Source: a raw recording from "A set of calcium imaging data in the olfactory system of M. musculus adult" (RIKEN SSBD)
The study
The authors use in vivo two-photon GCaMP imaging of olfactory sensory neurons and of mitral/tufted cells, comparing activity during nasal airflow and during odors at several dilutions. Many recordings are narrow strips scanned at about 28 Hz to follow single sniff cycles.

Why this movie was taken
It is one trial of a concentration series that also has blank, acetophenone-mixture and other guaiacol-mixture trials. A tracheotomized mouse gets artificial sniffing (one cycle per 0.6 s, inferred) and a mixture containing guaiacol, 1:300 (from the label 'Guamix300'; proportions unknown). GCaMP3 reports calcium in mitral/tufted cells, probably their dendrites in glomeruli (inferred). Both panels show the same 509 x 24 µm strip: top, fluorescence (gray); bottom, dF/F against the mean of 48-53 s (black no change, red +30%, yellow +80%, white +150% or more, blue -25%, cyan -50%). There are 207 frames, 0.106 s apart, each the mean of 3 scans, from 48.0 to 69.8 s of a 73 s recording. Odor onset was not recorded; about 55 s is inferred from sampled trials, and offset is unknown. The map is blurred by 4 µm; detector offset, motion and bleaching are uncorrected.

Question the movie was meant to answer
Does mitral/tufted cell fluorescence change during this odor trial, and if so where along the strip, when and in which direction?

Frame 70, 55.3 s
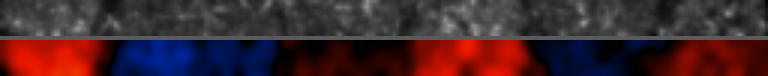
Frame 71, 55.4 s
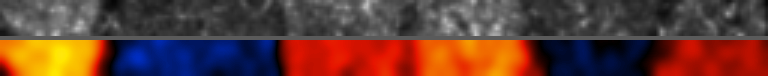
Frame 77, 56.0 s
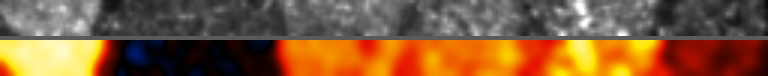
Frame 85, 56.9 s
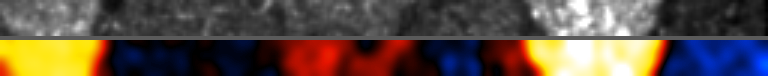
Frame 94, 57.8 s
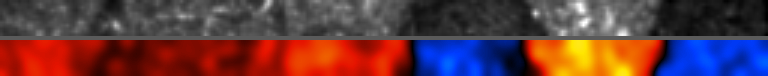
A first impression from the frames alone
Two separated glomeruli skip the same first odor sniff and rise together one cycle later. Frames: at 55.3-55.8 s both lie below their means when a sniff peak was due, while the other four are up. At 55.9-56.0 s one jumps to about 50-100% and the other climbs from about -15% to its mean. They lie on either side of the mid-strip and right-of-centre blocks. The notes report the same 0.6 s delay for second from the right at weaker dilutions, so slow build-up to threshold fits poorly. Inference: the first responders may trigger a shared inhibitory window about one sniff long, which odor-driven input then overcomes where it is strong.

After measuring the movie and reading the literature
One glomerulus skips the first odor sniff
In 4 of 4 odor trials from one mouse, one patch of smell-processing nerve endings stayed dark through the first odor sniff while its neighbors lit up, then switched on strongly at the next sniff; what holds it back was not tested.

The cause was not tested: these files have no sensory-axon recording, no block of inhibition and only one sniff rate. What follows is an observation on one glomerulus of one mouse.

At odor onset four of six blocks brighten on the first sniff. The second from the right (E) does not: it reads about -3 to -7% while neighbors on both sides climb, then reaches about +100% on the next sniff. This happened in 4 of 4 odor trials. At guaiacol 1:300, 1:900 and 1:8100 E followed the first responder by 0.64, 0.62 and 0.62 s, close to the 0.60 s sniff, whatever threshold was used; in the acetophenone mixture the wait was longer, 0.72-0.79 s. E starts 0.19-0.25 s before its local sniff peak in all four, near the phase of the early group, so it misses a cycle.

In the one blank E rose about 20% on the first cycle, without delay. Its absolute change was about twice that of the gaps beside it. Yet those gaps also rose 12-15%, so some of the change may be spread light, pressure or trace odor. It suggests, but does not prove, that E can respond promptly.

Inhibition from co-activated channels would explain the pattern (inference). The deepest dip and weakest second-sniff response come with the strongest early neighbors, in the acetophenone trial. Against it, 1:300 and 1:900 do not follow the order, C runs the other way, and E's dip in the two weaker trials is within baseline scatter. A late-acting component or inhibition at the sensory neurons is about as likely; PMC8059884 finds suppression already in the glutamate input.

The second glomerulus (B) behaves differently. It is clearly suppressed on the first sniff (z -11), but its 'rise' reaches only its mean, as sniff modulation on a lowered baseline. It crossed 15% together with E in 0 of 4 trials. A single window shared by both is not supported.

Could processing produce this? Averaging three scans blurs timing by about 0.1 s, and the 4 µm blur mixes only the borders; neither makes a 0.6 s wait in 20 of 20 sub-blocks. The gray panel, made without the baseline division, shows the same jump. The unsubtracted detector offset alters percentages, not order. The excerpt includes 7 s before onset. Slow axial motion was checked only by structure correlation.

Nearest known is gradual facilitation over inhalations (PMC8059884); what is left as new is an abrupt onset one sniff late, nearly unchanged by guaiacol dilution. The probable source paper could not be read, and its Figure S6 may plot these traces. Axon imaging of E and a changed sniff period would decide.

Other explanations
1. Sensory-axon origin (about 40%): a component that excites E becomes effective one inhalation late (wash-in, mucosal sorption, partial first inhalation), or another component transiently inhibits E's receptor. For: mixtures; PMC8059884 reports that MT suppression is nearly always matched in glutamate input. Against: no lengthening over 27-fold dilution; seen in two mixtures. Not excluded.
2. Intrinsic slow recruitment, such as external tufted cells entraining over sniffs (about 10%). For: PMC8059884 offers it for facilitation. Against: +25 to +114% in about 0.2 s; prompt rise in the one blank.
3. Late sniff phase, not a skip (about 5%). For: E's later modulation peaks about 0.2 s after the baseline peak (0.21, 0.19, 0.20 s). Against: its onset phase is near the early group's.
4. Artefact (about 3%): see full report; lateral motion, repeats and display scaling were checked, axial motion only indirectly (E structure correlation 0.9-1.0 through the skipped sniff).
5. For B alone: tonic suppression carrying ordinary sniff modulation (about 90%).

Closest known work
Nearest: PMC8059884 (opened): glutamate and calcium signals of MT cells over successive inhalations; adapting, facilitating, suppressive and biphasic glomeruli, and slowly increasing responses recruited at higher concentration. Same: glomerulus-specific change across sniffs. Differs: in the passages read, facilitation is gradual; it argues against postsynaptic lateral inhibition. Left as new: an abrupt onset one sniff late, with a delay that hardly changes over a 27-fold dilution, in one glomerulus of one mouse.
PMC12236928 (opened): early glomeruli recruit inhibition of later channels from about 30-60 ms, lasting more than 180 ms. Differs: within one sniff.
PMC6397952 (opened): 7 of 28 positive concentration-change responses are absent on the first sniff and appear only after an upward step. Differs: needs a step.
PMC6397951 (opened): onset latencies within about 150 ms; some juxtaglomerular cells take two or more inhalations to reach peak. Differs: peak, not onset.
PMC11908152 (opened): excitation and suppression of MT glomeruli grow together with concentration. Differs: no sniff-resolved onset in the passages read.
PMC3610170 and PMC7378796, opened: sniff-locked dynamics, no skipped sniff in the passages read.
Iwata et al. 2017: not available.

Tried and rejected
Rejected: repeated frames, lateral drift, palette saturation, threshold choice; late sniff phase as the main account; B and E as one class. Weakened, not rejected: that the strength of early neighbors sets E's dip (order not strict); that the blank proves prompt drive to E (broad transient, n=1). A pcc shift of (-5.1,-81.7) px in one averaged Acp window (frames 71-76) is taken to be a matching failure, as other windows gave 0 to 0.2 px; this was not checked further. Not testable here: sniff number versus seconds (all trials share 0.6 s), 28 Hz scans, axons, silencing of interneurons, the 1:2700 trial.

